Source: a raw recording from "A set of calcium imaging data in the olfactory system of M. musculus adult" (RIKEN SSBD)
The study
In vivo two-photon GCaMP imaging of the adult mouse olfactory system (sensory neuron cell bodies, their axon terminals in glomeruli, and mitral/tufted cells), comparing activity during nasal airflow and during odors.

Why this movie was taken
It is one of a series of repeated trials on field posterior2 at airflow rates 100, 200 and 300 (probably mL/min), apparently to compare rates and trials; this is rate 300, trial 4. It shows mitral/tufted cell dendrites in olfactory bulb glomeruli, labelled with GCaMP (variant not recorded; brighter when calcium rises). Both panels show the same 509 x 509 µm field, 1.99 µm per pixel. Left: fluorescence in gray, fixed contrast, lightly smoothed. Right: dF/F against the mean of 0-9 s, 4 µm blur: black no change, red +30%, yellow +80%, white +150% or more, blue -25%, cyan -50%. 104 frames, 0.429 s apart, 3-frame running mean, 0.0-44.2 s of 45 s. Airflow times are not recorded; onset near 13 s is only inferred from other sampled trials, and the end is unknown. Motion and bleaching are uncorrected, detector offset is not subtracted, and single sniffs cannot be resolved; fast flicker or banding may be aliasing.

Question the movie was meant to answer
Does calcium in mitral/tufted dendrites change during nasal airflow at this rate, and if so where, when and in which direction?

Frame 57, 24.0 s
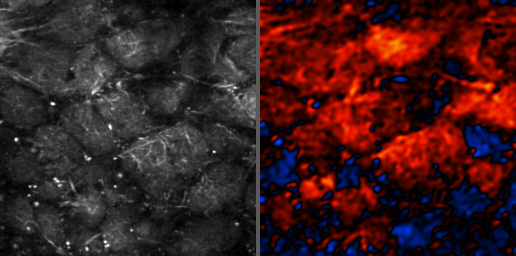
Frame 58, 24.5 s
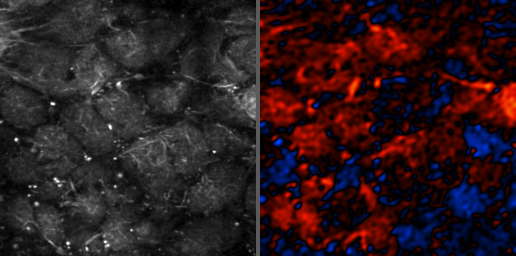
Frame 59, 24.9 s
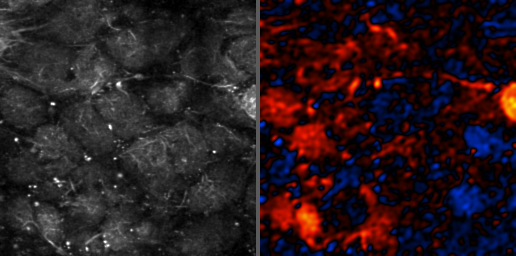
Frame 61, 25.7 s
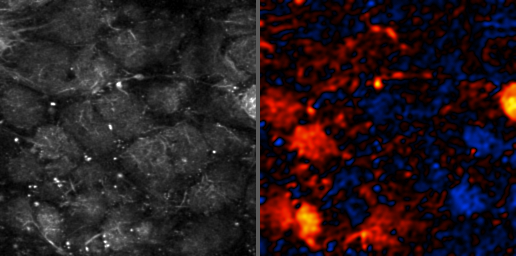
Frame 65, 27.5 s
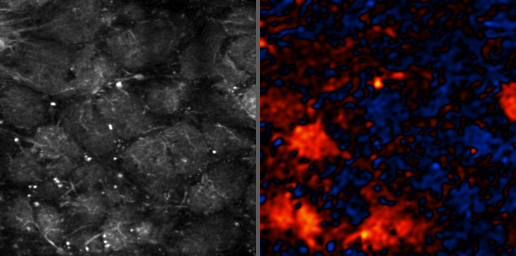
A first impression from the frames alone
Weakly driven or suppressed glomeruli show a delayed rise, with glomerulus-specific latency, when the main response ends. Frames: as strong responders collapse (23.2-24.5 s), mitral/tufted calcium climbs elsewhere. The small lower-left glomerulus goes from about 10% below its mean to 56% above and levels by 25.3 s. The small lower-edge one, over 20% below during the response, reaches about 30% and holds until about 30 s. The earlier notes report the same places and order in other trials. Established: lateral inhibition exists in the bulb, and suppression in these cells often mirrors reduced glutamate. Inference: one offset of drive starts several clocks, set by local inhibition or by rebounding sensory axons. The staggered order across glomeruli is less expected than a rebound itself.

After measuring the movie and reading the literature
Some glomeruli brighten when airflow response ends
In six of six recordings from one field, a small fixed set of mouse olfactory glomeruli brightens for several seconds just as the main response to nasal airflow ends, some faster than others, and most of them had not been silenced beforehand.

What could not be tested comes first. No movie has a different airflow duration, there is no stimulus trace, no sensory-axon recording of this field was examined, and all six movies are one field. So 'when airflow stops' and any mechanism are inference.

What is seen: as the main response collapses near 24 s, calcium rises in a separate set of mitral/tufted glomeruli. Five named regions (A, B, C, E, G) pass a strict noise test in 6 of 6 movies, two (D, F) in 5, and the small lower-edge glomerulus (C2) in only 2, because its baseline fluctuates. In trial 4 the small lower-left one goes from about -20% to +96% at 25.8 s. Registration does not change the rises, masks from other trials recover them, and A rises far more than its surround. The rounded glomerulus F could be spill. The three-frame mean could blur latencies, not produce the rise.

The order claim survives only coarsely. Over all eight regions ranks agree (W 0.91 in four trials, 0.84 in six movies), but among A, B, C and G they do not (W 0.45, p 0.16). Upper-left is earliest; C2, D and F are late. Most regions start with the fall and differ in rise speed. D and F were fitted better by a later onset in 8 of 8 fits, which speaks against my simpler account of one shared start.

The heading 'weakly driven or suppressed' is too narrow. Among 36 regions placed on anatomy alone, 4-7 rise per movie and just 1-2 of these had been suppressed; H1, suppressed in 5 of 6 movies, rises in 1. Yet lower sustained signal does go weakly with larger rise (rho -0.28 to -0.39, p<0.05 in 3 of 6 movies), so a part for inhibition stays open. The lower-left glomerulus rose most at rate 100, where its suppression had lifted (one movie).

Best account: a glomerulus-specific OFF response linked to the end of airflow (about 75%), with disinhibition, sensory OFF input or both. A fixed clock from onset is not excluded.

Nearest known is PMC3578271: OFF calcium responses and rebound in juxtaglomerular neurons after odor, including the duration test missing here. What is left as new is airflow, mitral/tufted tufts and a repeatable set of places. The probable source, Iwata and colleagues 2017, could not be read and may plot it. A new case of a known kind.

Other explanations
1. Disinhibition or post-inhibitory rebound. For: C2 suppressed in 6/6, A in 5/6, C in 3/6 movies; weak negative trend. Against: H1, no significant suppression in E, D or G, Fisher p 0.12-0.53. 45% as main cause in A, C and C2; unlikely as general rule.
2. Sensory-axon OFF input (pressure, flow direction, residual odor). For: E has an onset transient and an end transient in 6/6. Against: axons of this field not seen; stimulus not recorded. 35%.
3. Several independent clocks set by inhibition (first reader). For: coarse order W 0.84-0.91; later fitted onset in D and F. Against: order among A, B, C and G not reproducible, most onsets within about a second of the fall and sampling. 20%.
4. Fixed clock from airflow onset. Duration is the same in every movie; trial 300_1 ended about 0.2-0.4 s later but was too small a shift to use. 15%, not excluded.
5. Drift, focus, bleaching, spill. Registered shifts under 1 px; A rises 0.127 against 0.027 in its surround, but F only 0.008 against 0.012, so F may be spill. Under 3% for A, B and C.
6. Spontaneous fluctuation. Unlikely for A, B, C, E and G (6/6); cannot be dismissed for C2 from single trials (2/6).

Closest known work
Nearest opened: PMC3578271. Juxtaglomerular neurons in mouse give calcium OFF responses whose latency follows odor duration; 4 of 7 odor-inhibited neurons rebound above prestimulus firing at odor end. Same: OFF and rebound in the glomerular layer. Left as new: airflow rather than odor, mitral/tufted tufts, a repeatable set of glomeruli in one field. That paper did the duration test that is missing here.
PMC6397952 (opened in passages): some mitral/tufted cells respond to odor concentration decrements, likened to OFF; odor steps at constant flow, spikes.
PMC8059884 (opened in passages): mitral/tufted calcium suppression nearly always with glutamate suppression; odor, no airflow offset in passages seen.
PMC8578712 (opened in passages): suppression persists under GABA-B block, so largely not presynaptic inhibition of sensory axons.
PMC13116878 (opened in passages): cites Iwata for airflow responses in about 50% of axon glomeruli and 80% of mitral dendrite glomeruli; no offset seen.
PMC3027679 (opened in passages): nasal flow patterns rat mitral/tufted firing; no offset seen.
PMC7378796 (opened in passages): sniff-locking, cites Iwata; no offset seen.
Balu and Strowbridge 2007, rebound discharges in mitral cells: only cited in a check, not opened.

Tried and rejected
Motion, gamma and saturation as the cause. Spill from surroundings: rejected for A and C, not for F. Rebound in proportion to suppression: not found in 11 named ROIs, weak trend in tiles and anatomical ROIs. A fine order of eight clocks: not supported among A, B, C and G. My earlier idea that the late D and F onsets are only old drive decaying under a common rise: fitted onset was later in 8/8, so weakened. Separating offset from a fixed clock by jitter: too little jitter. Steepest-slope latency: too coarse. G decay-plus-rise fit: poor. Last literature search was refused, budget spent.

